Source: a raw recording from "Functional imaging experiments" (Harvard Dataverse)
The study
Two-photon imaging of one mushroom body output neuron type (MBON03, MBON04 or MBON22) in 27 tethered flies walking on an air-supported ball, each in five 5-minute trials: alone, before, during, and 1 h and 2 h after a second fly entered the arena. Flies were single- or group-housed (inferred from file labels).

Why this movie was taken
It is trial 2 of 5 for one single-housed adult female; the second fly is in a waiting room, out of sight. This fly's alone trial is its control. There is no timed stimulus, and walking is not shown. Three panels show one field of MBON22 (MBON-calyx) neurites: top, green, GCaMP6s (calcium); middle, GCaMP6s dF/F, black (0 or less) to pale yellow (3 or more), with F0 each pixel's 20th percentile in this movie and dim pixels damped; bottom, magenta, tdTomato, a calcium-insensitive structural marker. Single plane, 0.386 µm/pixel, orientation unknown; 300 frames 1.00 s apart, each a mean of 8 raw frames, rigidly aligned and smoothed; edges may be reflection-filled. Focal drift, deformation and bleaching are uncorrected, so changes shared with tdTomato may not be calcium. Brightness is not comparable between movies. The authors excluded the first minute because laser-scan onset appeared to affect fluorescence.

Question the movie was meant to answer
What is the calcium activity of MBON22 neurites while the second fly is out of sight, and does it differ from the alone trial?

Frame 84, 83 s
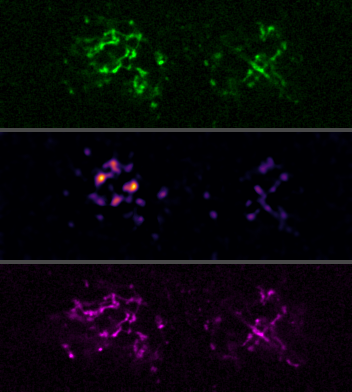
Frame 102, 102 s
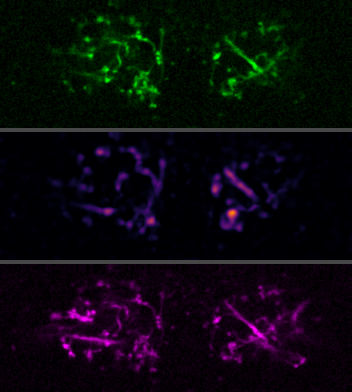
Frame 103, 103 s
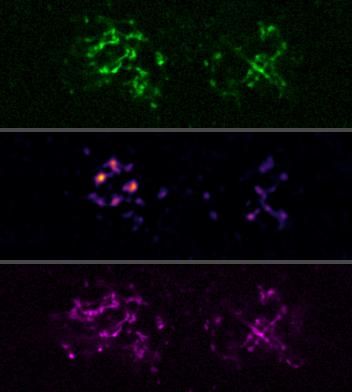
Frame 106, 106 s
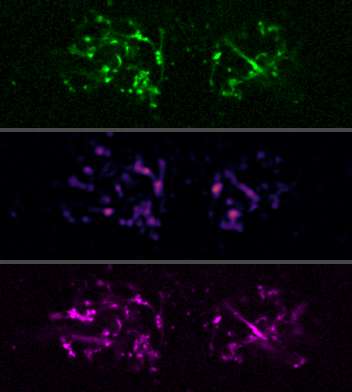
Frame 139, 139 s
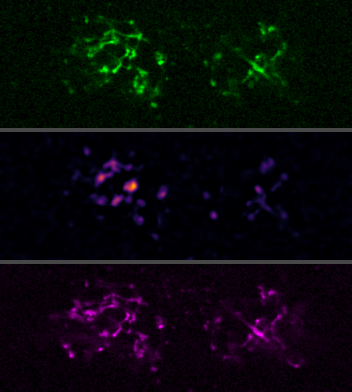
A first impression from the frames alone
Slow calcium rises in the lateral processes, in step on both sides, without the central dendrites. Measurements in the notes show lateral GCaMP6s rising about 30 to 60% above matched views near 53-64, 116-128 and 200-214 s, together on the two sides (correlation about 0.9), while tdTomato stays nearly level. Central beaded dendrites show no comparable gain at matched views. Focus and bleaching should move both markers, so a local calcium change is the simplest reading. Background and anatomy do not predict this compartment difference. Inference: MBON22 dendrites outside the calyx may follow a shared internal state or input, or a second labelled cell type may be responsible. The hidden fly is not shown to be the cause, because lateral rises also occur in the alone trial.

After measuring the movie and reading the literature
Dim outer fibres pulse together, main arbor steady
In one fly's trial, dimly calcium-labelled fibres at the outer edges of the field brightened four times in step on left and right while the bright main arbor stayed nearly flat; they probably belong to a different cell type from the one being studied.

Limits first. All data are from one fly; the driver line, off-target labelling and walking were not available, so the identity of the fibres and the cause of their activity are untested.

The movie should report MBON22 calcium while a second fly is hidden. It shows two beaded arbors either side of the midline and, at their outer edges, strongly red but faintly green processes. The first reader saw green rises in those processes, both sides together, without the central arbors.

That is confirmed here. Most visible change is focus, so I compared each frame with tdTomato-matched frames of the same trial. A blind threshold gave four events after frame 60: 4 of 4 bilateral, 0 of 4 with a main-arbor ratio rise. In the wider windows lateral green rose 18-54%, red changed -6 to +14%, and main-arbor green stayed within 4%. The sides correlate at 0.93 (shift-null maximum 0.32), and at 0.95 in the stillest frames. The residual map has the neurites' shape in green, not red.

Could processing have made it? Frames average 8 raw frames after rigid alignment. Averaging and alignment act on both colours alike, so a green-only change is not expected from them, but they leave deformation uncorrected. Two windows have some red rise, and lateral ratio falls when the image moves (r -0.43). Two-colour background light rises near 50-57 and 126 but does not track the signal (r -0.01).

Across all five trials 16 of 18 events are bilateral, but there are none at 2 h, and the weakly masked alone trial has 3 of 5. The main arbor also rose in 6 of 18, all in other trials. Events occur in the alone trial, so the hidden fly is not needed.

The lateral fibres form a distinct class: the pixel G/R histogram has two peaks in 5 of 5 trials, and one long process keeps a low ratio for about 23 um, under the arbor's edge, instead of grading into it. A second labelled cell type is the better reading (inference, about 70%). MBON-calyx terminals project bilaterally to the crepine, and arbors 52 um apart fit that better than two calyces; the 'central dendrites' are then probably axon boutons. A local MBON22 compartment is not excluded.

I could not find the source paper. The nearest result I opened is brain-wide walking-related activity. What remains new is small: a bilateral signal in a low-ratio neurite class in an MBON22 recording, and a caution that whole-field masks may mix two sources.

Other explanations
1. A different compartment of MBON22 with lower resting calcium: about 17%. For: bilateral projection of the same neuron; main arbor also rises in 6 of 18 events. Against: step in marker ratio; main arbor flat in 4 of 4 events here.
2. Residual focus, deformation or motion: about 8%. For: very large focal shifts, red up 6-14% in two windows, motion correlation -0.43, and alone-trial event 287-300 with red 1.12. Against: red level or lower in two windows, still-frame correlation 0.95, neurite-shaped residual in green not red.
3. Diffuse light or scan onset: about 3%. For: two-channel background rises near 50-57 and 126. Against: background r -0.01 here; events long after onset. (In the 'during' trial the background r is -0.33/-0.37.)
4. tdTomato bleed-through: about 2%. May lift the dim baseline; cannot give green rises without red.
Walking or arousal as driver: untested.

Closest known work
Nearest opened: PMC10168698 (passages): spontaneous walking raises activity across most fly brain regions and neuron classes. Same: shared slow activity. Different: not MBON22 or these neurites in the passages read. Left as new: bilateral events in a distinct low-G/R set of neurites in an MBON22 recording.
PMC4273437 (Aso 2014, passages opened): MBON-calyx/MB-CP1 has dendrites in calyx, pedunculus and lateral horn, terminals bilaterally in crepine; lines MB622B, MB242A. Anatomy only in passages read.
PMC7909955 (passages opened): lists MBON22 and its input to MBON24. No activity.
PMC10945696 and PMC11778931 (searched inside, no match for MBON22, MBON-calyx or MB-CP1).
PMC6395010 (abstract only): global rise with walking.
PMC7541083 (abstract only): compartmental activity in APL, principle of rival 1.
PMC7582864 (abstract only): social experience and gamma lobe.

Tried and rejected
Raw traces and unmatched G/R: dominated by focus. Alone trial with the fixed mask: 34 right pixels, left-right r 0.10; a relaxed mask of 103 pixels gives 0.45, so that trial is weak. Slope method: left-right r 0.41 in 'during' and 0.58 in 'alone', lower than the ratio method. Low versus main-arbor ratio in 'during': r 0.44/0.52, falling to 0.18/0.23 after removing slow trends. Main-arbor left-right correlation 0.53-0.92: the main arbor is not silent in other trials, or shares bleaching/onset trends. Image motion as a walking proxy: sign and lag inconsistent across trials. Along-process ratio profile at 1 h: the peak tracker left the process, so unused. Social-exposure effects, including the 2 h loss of events: rejected, one fly and different focus.

